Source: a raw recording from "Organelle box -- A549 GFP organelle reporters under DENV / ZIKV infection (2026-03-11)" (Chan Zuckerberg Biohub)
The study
Live A549 human lung adenocarcinoma cells, each well carrying one GFP-tagged organelle marker, were imaged in 3D every 6 h on a spinning-disk confocal, uninfected or with Dengue or Zika virus. For this marker there are 17 uninfected fields (wells A6, B6), 9 Dengue (C6) and 9 Zika (D6).

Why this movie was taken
It is one uninfected control field, well B6, a reference for the infected wells. Left: GFP-tagged GOLGA2, a Golgi apparatus marker, as the archive's maximum projection, which may not span the cells' whole depth. Right: label-free phase of the same field, one plane. Four frames, at 0, 6, 12 and 18 h after the first; filming began a few hours after virus was added to the infected wells (dose not given). Scale 0.353 µm per pixel. GFP is reduced in size and shown at gamma 0.7 with fixed contrast; the brightest parts can saturate. Bleaching, drift and focus are not corrected. Cells can move, divide or detach unseen between frames. Fields of one well may overlap and are not independent replicates. The field was not chosen for what it shows and may be uneventful.

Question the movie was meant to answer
Without virus, what do the GOLGA2 signal and the cells look like over 18 h, and does anything change?

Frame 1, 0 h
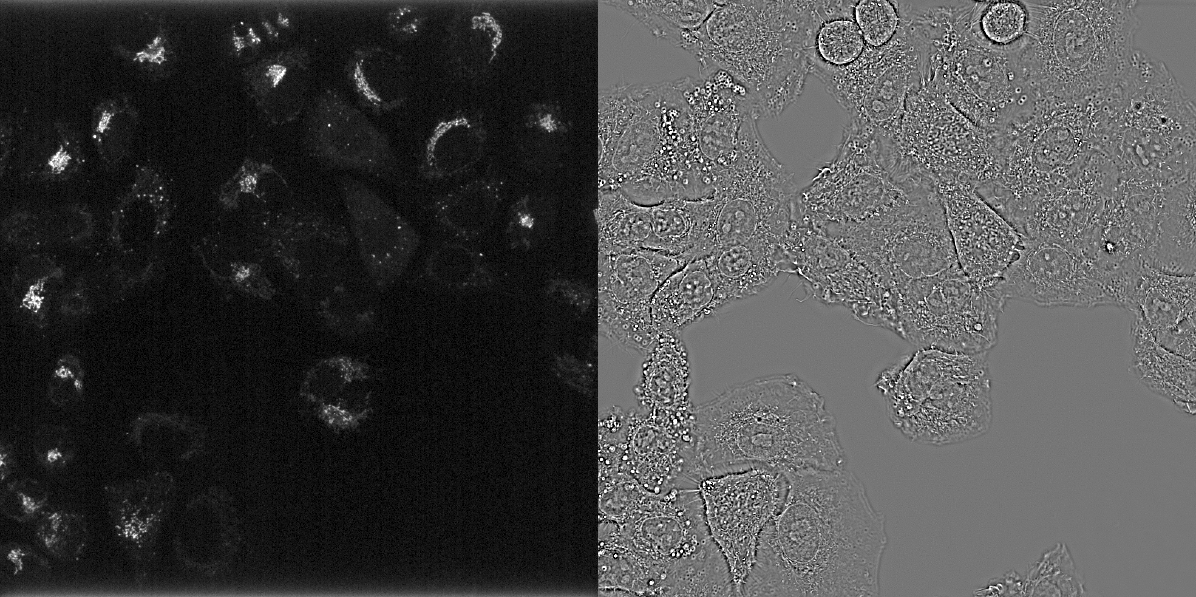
GOLGA2 (GM130) is a peripheral protein on the cytoplasmic face of the cis-Golgi, where it helps tether vesicles arriving from the ER and supports the linking of stacks into a ribbon. In interphase mammalian cells, microtubules and dynein normally gather that ribbon beside the nucleus near the centrosome; at mitotic entry, phosphorylation of GM130 contributes to its disassembly. Flaviviruses bud into the ER and mature through the Golgi, so this uninfected field shows how much Golgi variation arises without virus.

The A549 cells form a subconfluent epithelial sheet, with spread cells extending thin lamellae into open ground, roughly 30% of the field. Many hold an intact Golgi, either a compact, reticulated cluster beside the nucleus or a crescent wrapped around it. Others carry scattered GOLGA2 puncta around the nucleus or only faint, diffuse signal, so Golgi organisation and tag level already differ between neighbours. Low expression, a dispersed Golgi or limited projection depth could each explain the weak cells.

Three cells at the top edge are rounded, with GOLGA2 in separate clumps. Two of them touch, and each carries two clumps, set roughly along the line joining the cells. They are probably sisters in cytokinesis, when each daughter re-forms one Golgi element near the midbody and one near the centrosome (PMC5879097), though without a DNA marker loosely attached or dying cells remain possible. Some cells at the left are packed with refractile vesicles, perhaps lipid droplets or vacuoles, so this baseline is not uniform.

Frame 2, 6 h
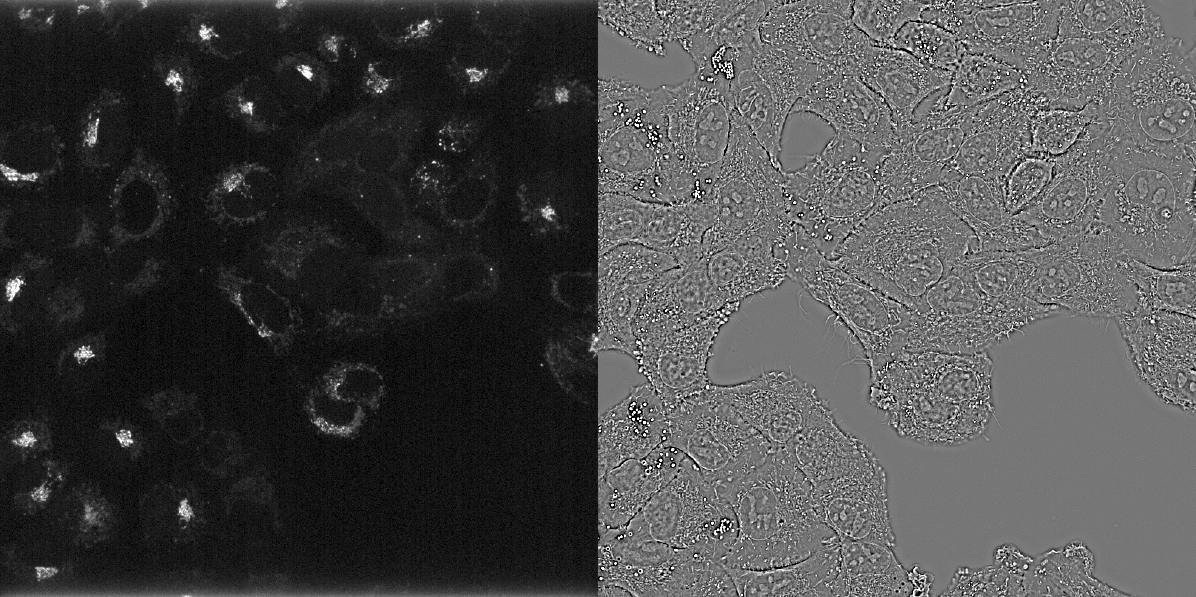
The uninfected sheet is still spreading and probably dividing, while each cell's Golgi adapts to its shape. Cells have advanced into open ground, cutting it from roughly 30% to 22% of the field and narrowing the gaps. The cell at the sheet's lower margin, already abutting it at 0 h, now clearly holds two nuclei, with GOLGA2 curved around each. Its two separate GOLGA2 masses at 0 h suggest it was binucleate then too, perhaps after an earlier failed cytokinesis.

The three rounded cells at the top are gone. Flat cells with compact Golgi now occupy that area, which fits mitotic exit and ribbon reassembly, though detachment cannot be excluded. Toward the right, two small, sharply outlined neighbours each hold many separate GOLGA2 puncta near where a cell with a crescent Golgi sat at 0 h. They may be its daughters, rebuilding the Golgi after mitotic disassembly. At lower left, a contracted cell with scattered GOLGA2 granules has given way to flat cells, some with compact Golgi, but whether it spread or divided is unseen.

In a cell at the sheet's edge, probably the same one as before, the compact cluster has stretched into a strip along an elongated nucleus, perhaps as the cell polarised and migrated. A cell with dispersed puncta still has some around its nucleus, now over more diffuse signal, so a scattered Golgi pattern can persist without virus.

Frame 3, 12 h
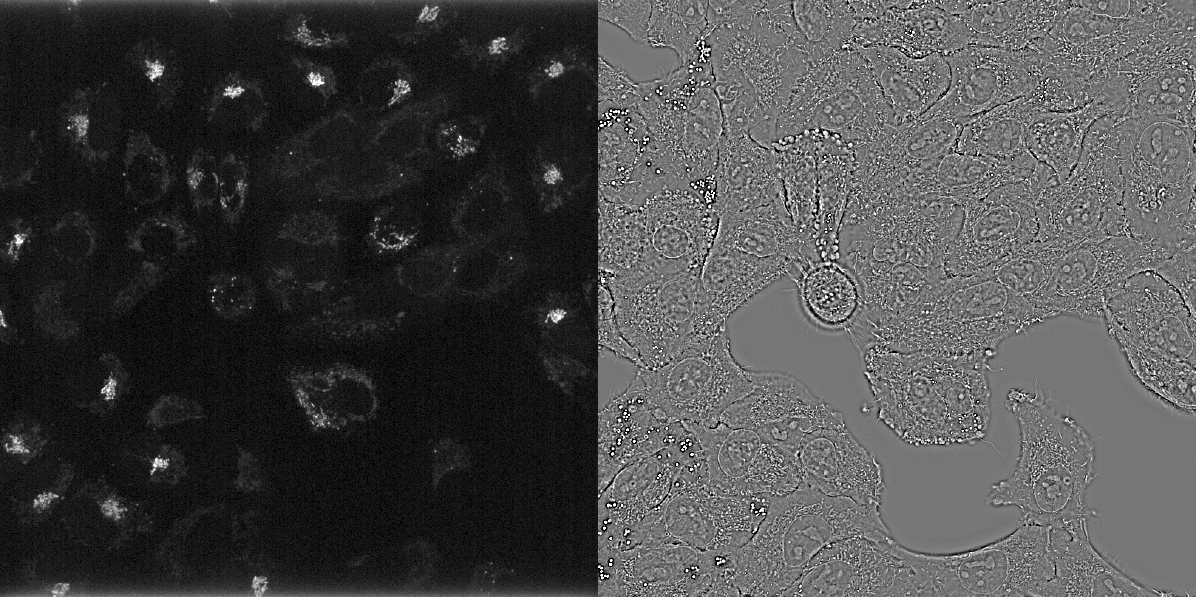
The uninfected cells continue to cycle, and division is now the clearest source of Golgi change. At the sheet's edge, probably the cell whose Golgi lay in a strip at 6 h has rounded into a smooth sphere. Its GOLGA2 is now a few discrete spots over diffuse haze, as expected when mitotic kinases break the ribbon into fragments and vesicles. Without a DNA marker its stage is unknown, and cell death remains possible.

Just above, two narrow cells lie side by side where one cell with a compact Golgi sat before. Each holds GOLGA2 patches around its nucleus, so they are probably new daughters rebuilding ribbons. The suspected daughters toward the right, if tracked correctly, now have denser clusters, supporting progressive reassembly.

Cells have closed the small upper gap, and another has spread into the lower clearing. Many non-dividing cells keep compact juxtanuclear Golgi, so fragmentation is confined to individual cells.

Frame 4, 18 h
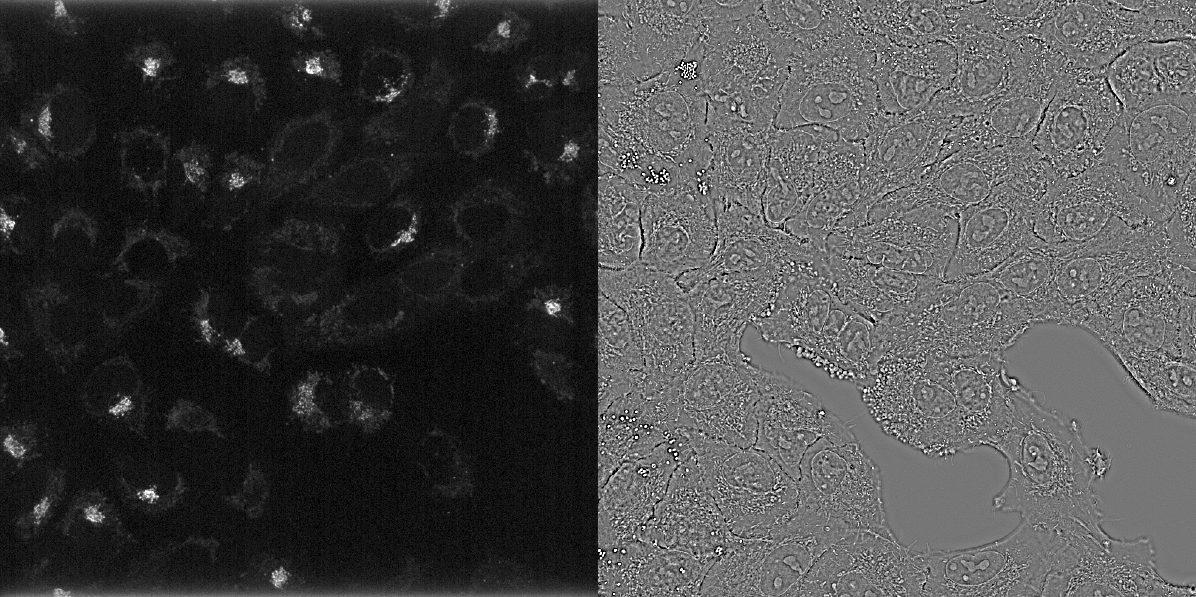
The rounded edge cell has evidently left mitosis, which makes death, left open at 12 h, unlikely. Beside its former position lies flattened cytoplasm with separate nuclei and two compact GOLGA2 clusters, each against a different nucleus and both on the side nearer the clearing. These are probably two daughters, but no border between them is resolved, and a smaller nuclear outline between the two could belong to either or to a neighbour. Dephosphorylation of Golgi tethers such as GRASP65 (PMC4701983) and renewed dynein transport along microtubules probably let the fragments fuse and gather within these 6 h.

At upper right, another cell has probably just divided. Where one flat cell held a single compact cluster, two small cells now lie pressed together inside a sharp outline, with a line between them and a smaller GOLGA2 cluster in each.

The suspected daughters above the edge cell have spread, and their perinuclear patches have condensed into one main cluster each. Those toward the right, if tracked correctly, have gathered their remaining fragments into tighter crescents against the nucleus, continuing their reassembly. The cell bordering the clearing keeps its two nuclei, with Golgi beside each, so no recent division is needed to explain it.

The sheet has joined the lower cell, splitting the clearing, and only about a tenth of the field remains open. Many weakly labelled cells remain diffuse, probably reflecting stable expression differences. Over 18 h, Golgi change is local and largely tied to division, without field-wide fragmentation.

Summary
GOLGA2 sits on the cis-Golgi, where it helps capture vesicles and link stacks. Microtubules and dynein normally gather these stacks beside the nucleus, and mitotic phosphorylation disperses them. At 0 h many A549 cells held compact or crescent-shaped Golgi, while others had scattered puncta or faint signal. Three rounded cells had clumped GOLGA2, two of them probably sisters in cytokinesis, and by 6 h flat cells occupied that area.

The best-supported sequence is in one sheet-edge cell. Its Golgi was compact at 0 h and stretched along the nucleus at 6 h. The cell was round with spotty, hazy GOLGA2 at 12 h. By 18 h flattened cytoplasm with separate nuclei and two compact clusters, both on the side nearer the clearing, had replaced it, probably two daughters. A neighbouring pair, probably new daughters at 12 h, had gathered their patches by 18 h, and a further probable division appeared at upper right between 12 and 18 h. Meanwhile, the sheet closed its upper gap by 12 h and bridged the lower clearing by 18 h, and open ground fell from roughly 30% to 10% of the field.

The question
The movie answers partly. Without virus, the cells remain largely attached, spread and apparently divide. Compact juxtanuclear Golgi is common in all four frames, and fragmentation never becomes field-wide. The clearest change is breakdown and regrouping of one cell's Golgi from 6 to 18 h, which fits mitosis. Dispersed or faint GOLGA2 also occurs in flat cells, so it is not by itself a sign of infection, and division does not explain every case: one flat cell's puncta faded into diffuse signal by 12 h without forming a visible ribbon. Six-hour gaps and the absence of a DNA marker leave lineages inferred. Uncorrected bleaching and focus prevent conclusions about GOLGA2 amount, and one field cannot establish how often dispersal occurs or how infected wells differ.

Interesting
1. Two cells toward the right, perhaps sisters, gathered their Golgi stepwise. At 6 h each held about 16 separate GOLGA2 pieces, the largest about a fifth of the bright area; by 12 h the largest held about 70%, and by 18 h about 90% or more. Golgi elements normally begin re-forming in each daughter during cytokinesis (PMC5879097), so this could be unusually slow ribbon assembly or dispersal unrelated to division. Confidence is low because tracking is uncertain. Imaging every 5–10 min with DNA and microtubule markers would decide.

2. The cell bordering the clearing has two nuclei at 6, 12 and 18 h, and two GOLGA2 masses already at 0 h; no frame caught it rounded. It is probably a long-standing binucleate cell; confidence is fairly high from 6 h onward. Another uninfected field also holds a cell that appears binucleate through all 18 h. Membrane and DNA labels would test this, and centrosome labelling would show whether each Golgi has its own organising centre.

3. Refractile vesicles look fewer by 18 h in both vesicle-rich patches, at upper left and lower left, though clusters persist in each. If they are lipid droplets, cells may be consuming or sharing out stored lipid, which matters because dengue virus degrades droplets to fuel replication (PMC11377701). Confidence is low, since phase is one plane, focus may differ between frames and cells move. BODIPY and LysoTracker staining through the full depth would identify them.

